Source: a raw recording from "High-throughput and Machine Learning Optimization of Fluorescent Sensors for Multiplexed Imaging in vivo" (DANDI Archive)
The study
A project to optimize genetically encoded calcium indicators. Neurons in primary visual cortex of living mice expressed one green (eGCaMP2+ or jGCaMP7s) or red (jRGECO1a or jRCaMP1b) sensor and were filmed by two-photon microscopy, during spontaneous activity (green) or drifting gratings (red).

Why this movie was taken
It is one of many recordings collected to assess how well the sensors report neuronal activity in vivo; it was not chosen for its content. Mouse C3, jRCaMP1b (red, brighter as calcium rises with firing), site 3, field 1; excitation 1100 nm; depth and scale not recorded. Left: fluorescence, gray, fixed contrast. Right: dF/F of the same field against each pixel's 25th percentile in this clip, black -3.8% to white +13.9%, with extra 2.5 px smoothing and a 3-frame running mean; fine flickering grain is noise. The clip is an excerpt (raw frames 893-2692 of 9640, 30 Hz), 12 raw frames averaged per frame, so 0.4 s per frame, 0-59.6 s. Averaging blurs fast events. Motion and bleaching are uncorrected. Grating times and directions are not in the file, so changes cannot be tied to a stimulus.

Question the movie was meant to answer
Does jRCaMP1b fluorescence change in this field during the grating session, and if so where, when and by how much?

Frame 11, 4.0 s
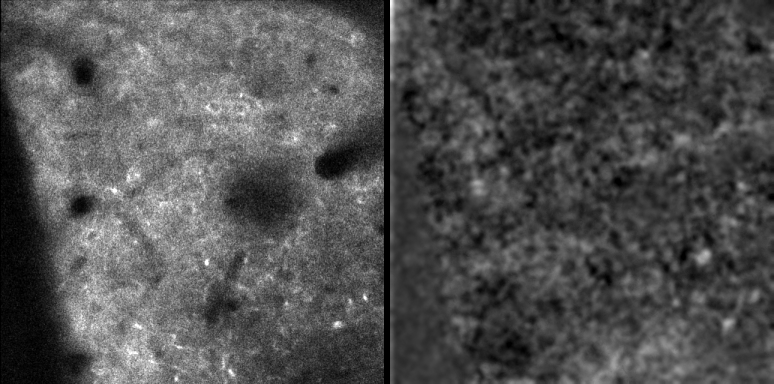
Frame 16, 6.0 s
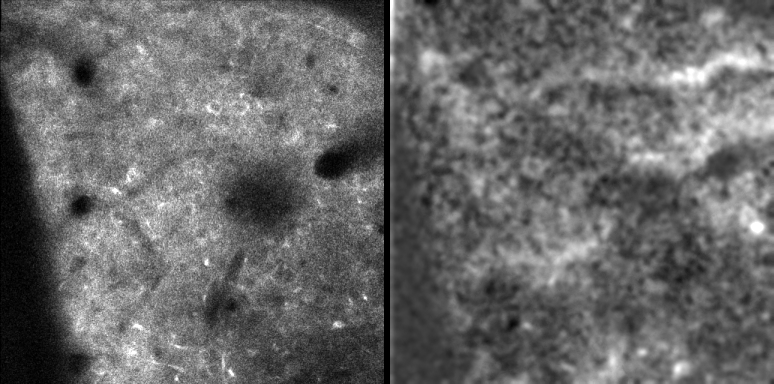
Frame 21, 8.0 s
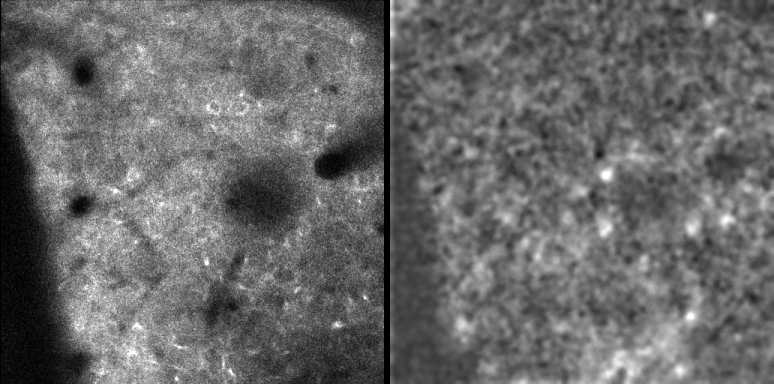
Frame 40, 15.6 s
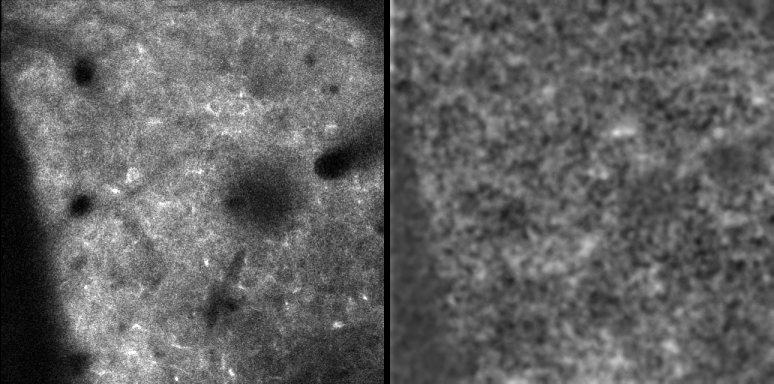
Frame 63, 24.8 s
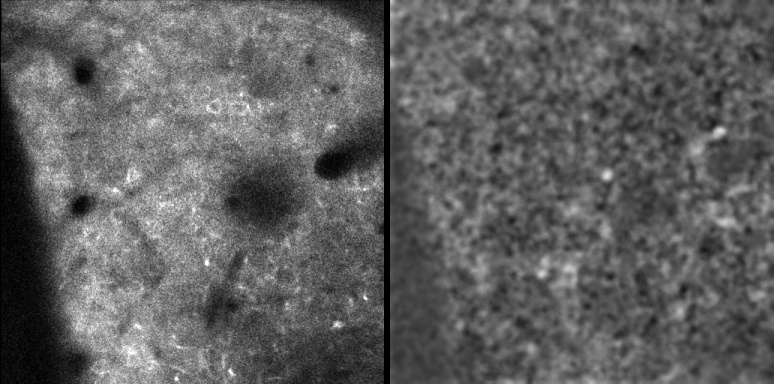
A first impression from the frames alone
One neuron brightens in every dim phase, opposite to its neighbours. Seen: this cell rises while the field dims in all cycles, including 3.2-3.6, 11.6-12.0, 19.2-21.6, 27.2-28.0, 35.6-37.2 (weaker), 43.2-44.0, 51.6-53.6 s, and begins again at 59.6 s. It is 16-23% above surroundings at its strongest, so subtraction of a falling background alone does not make it. Inference: an off-responsive neuron, or one suppressed by gratings that rebounds. It answers trials where other cells skip, which suggests little direction selectivity. Grating times are assumed.

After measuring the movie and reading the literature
One visual neuron fires after each grating ends
In one field of mouse visual cortex, a single neuron brightened in each of the seven complete dim phases we could see, which are probably the blank periods after a moving pattern ended, while most of the field brightened when the pattern was probably on.

Not testable here: the stimulus trigger, direction order, behaviour and the other 32 of 40 trials are not in the files. The claim is therefore narrow: one cell, one movie, seven complete cycles.

Most of this field brightens and dims on an 8-s rhythm. One ring-shaped neuron is quiet while the field is bright and lights up as it fades. The rise is in raw fluorescence, confined to the soma, gone by 9-11 px, and slightly reversed in the surround. Image shift is at most 0.05 px. Averaging and excerpting blur its timing and limit its count but do not produce a ring.

It occurs in seven of seven complete low phases, with peaks of 9.3-21.3%. An eighth, cut off at the clip end, is ambiguous. My first threshold test used the frames it then judged. Held out, 33 of 67 blank frames and 1 of 64 grating frames exceed threshold; without neuropil subtraction, 21 of 67 and 0 of 64. No control disc among 2000 passes in more than four trials, and a phase shuffle gives p=0.0002.

The low phase is probably the blank. 9640 frames make 40 cycles of 8.03 s, matching the published 4-s blank then 4-s grating protocol for these sensors, and all five same-mouse fields rise 3.9-4.3 s into that clock. The neuron reaches half-rise at 0.89 s, soon after the inferred end of the grating.

Several measurements weaken a stronger story. The neuron is not a mirror image of its neighbours (raw correlation -0.07). Grating-driven spots in the same movie also rise and fall late, 4.46 and 1.34 s, so the grating may have ended later than assumed, and any extra delay shrinks to one or two averaged frames. Two trials show a second late peak and two start slowly, leaving room for sustained release in a contrast-suppressed cell. Rebound and true offset drive cannot be separated. Flatness during the grating argues against a plain luminance-OFF cell, but not at 1 Hz resolution. Little direction selectivity is possible but unproven.

No comparable cell appears in four other fields of this mouse (best 2.4% against 6.9%); the fifth movie cannot test it.

The nearest paper I opened (PMC4537103) describes delayed V1 activity after brief flashes and mentions a well-known OFF response. What remains new is only a clean single-cell example after long gratings: ordinary in kind.

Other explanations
1. Blank-preferring or suppressed-by-contrast cell with sustained release, about 12%. For: late blank exceeds grating (mean 4.4 vs -1.2%, median 2.7 vs -1.2), and trials 6 and 10 stay high (10.6, 11.9%). Against: the other five trials have late-blank means of -0.2 to 4.6%, lower than their early bursts in four of those five.
2. Luminance-OFF simple cell, about 5%. Against: flat during grating, mean -1.2%, SD 2.0, though 0.4-s averaging cannot show 1 Hz modulation; screen luminance not recorded.
3. Grating-onset response with about 4.9 s latency, under 2%.
4. Arousal, running or eye movement at offset driving the cell, about 5% and overlapping with the best explanation. Not testable.
5. Subtraction, neuropil, hemodynamic or motion artefact, under 1%: raw ring, no surround rise, shift at most 0.05 px.

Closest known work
Nearest opened: PMC4537103 (passages). Same: delayed post-stimulus activity in mouse V1, including calcium. Differs: follows brief flashes (17-50 ms), is orientation selective, and the LFP form was not evident for flashes over 200 ms; here gratings last about 4 s. It also mentions a 'well-known OFF response'. Left as new: only one example cell, with jRCaMP1b, after long gratings.
PMC4846379 (passages): same sensor and area, matching trial timing; analyses grating responses; no offset cell in the passages read.
PMC7591255 (passages): VIP cells suppressed by contrast and weighted to blank sweeps; cell type known, no offset burst in the passages read.
PMC6181368 (passages): jRGECO1a V1 grating responses; OFF types described in retina.
PMC2441438 (abstract only): ferret OFF responses depend on stimulus duration.

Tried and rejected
Field-subtraction and motion artefacts: rejected. Anticorrelation as the description: rejected (raw r=-0.07). My own in-sample threshold: replaced by the held-out test. '8 of 8': narrowed to 7 of 7 complete blanks. 'Clearly delayed': withdrawn after comparison with grating-driven spots in the same movie. Candidates in the other movies: weak discs without a ring. In this movie (250,131) scores 3.1% in 6 of 7 trials, driven by a few trials.
Processing: excerpting limits the count to 7.5 trials, and the cell was picked from this clip, so the p value is for timing, not for the choice of cell; 2000 control discs address that choice. The right panel's smoothing and 3-frame mean were not used for measurements; 12-frame averaging blurs timing by about 0.4 s but cannot make a ring rise in raw light. Two-photon is a single plane, not a projection.

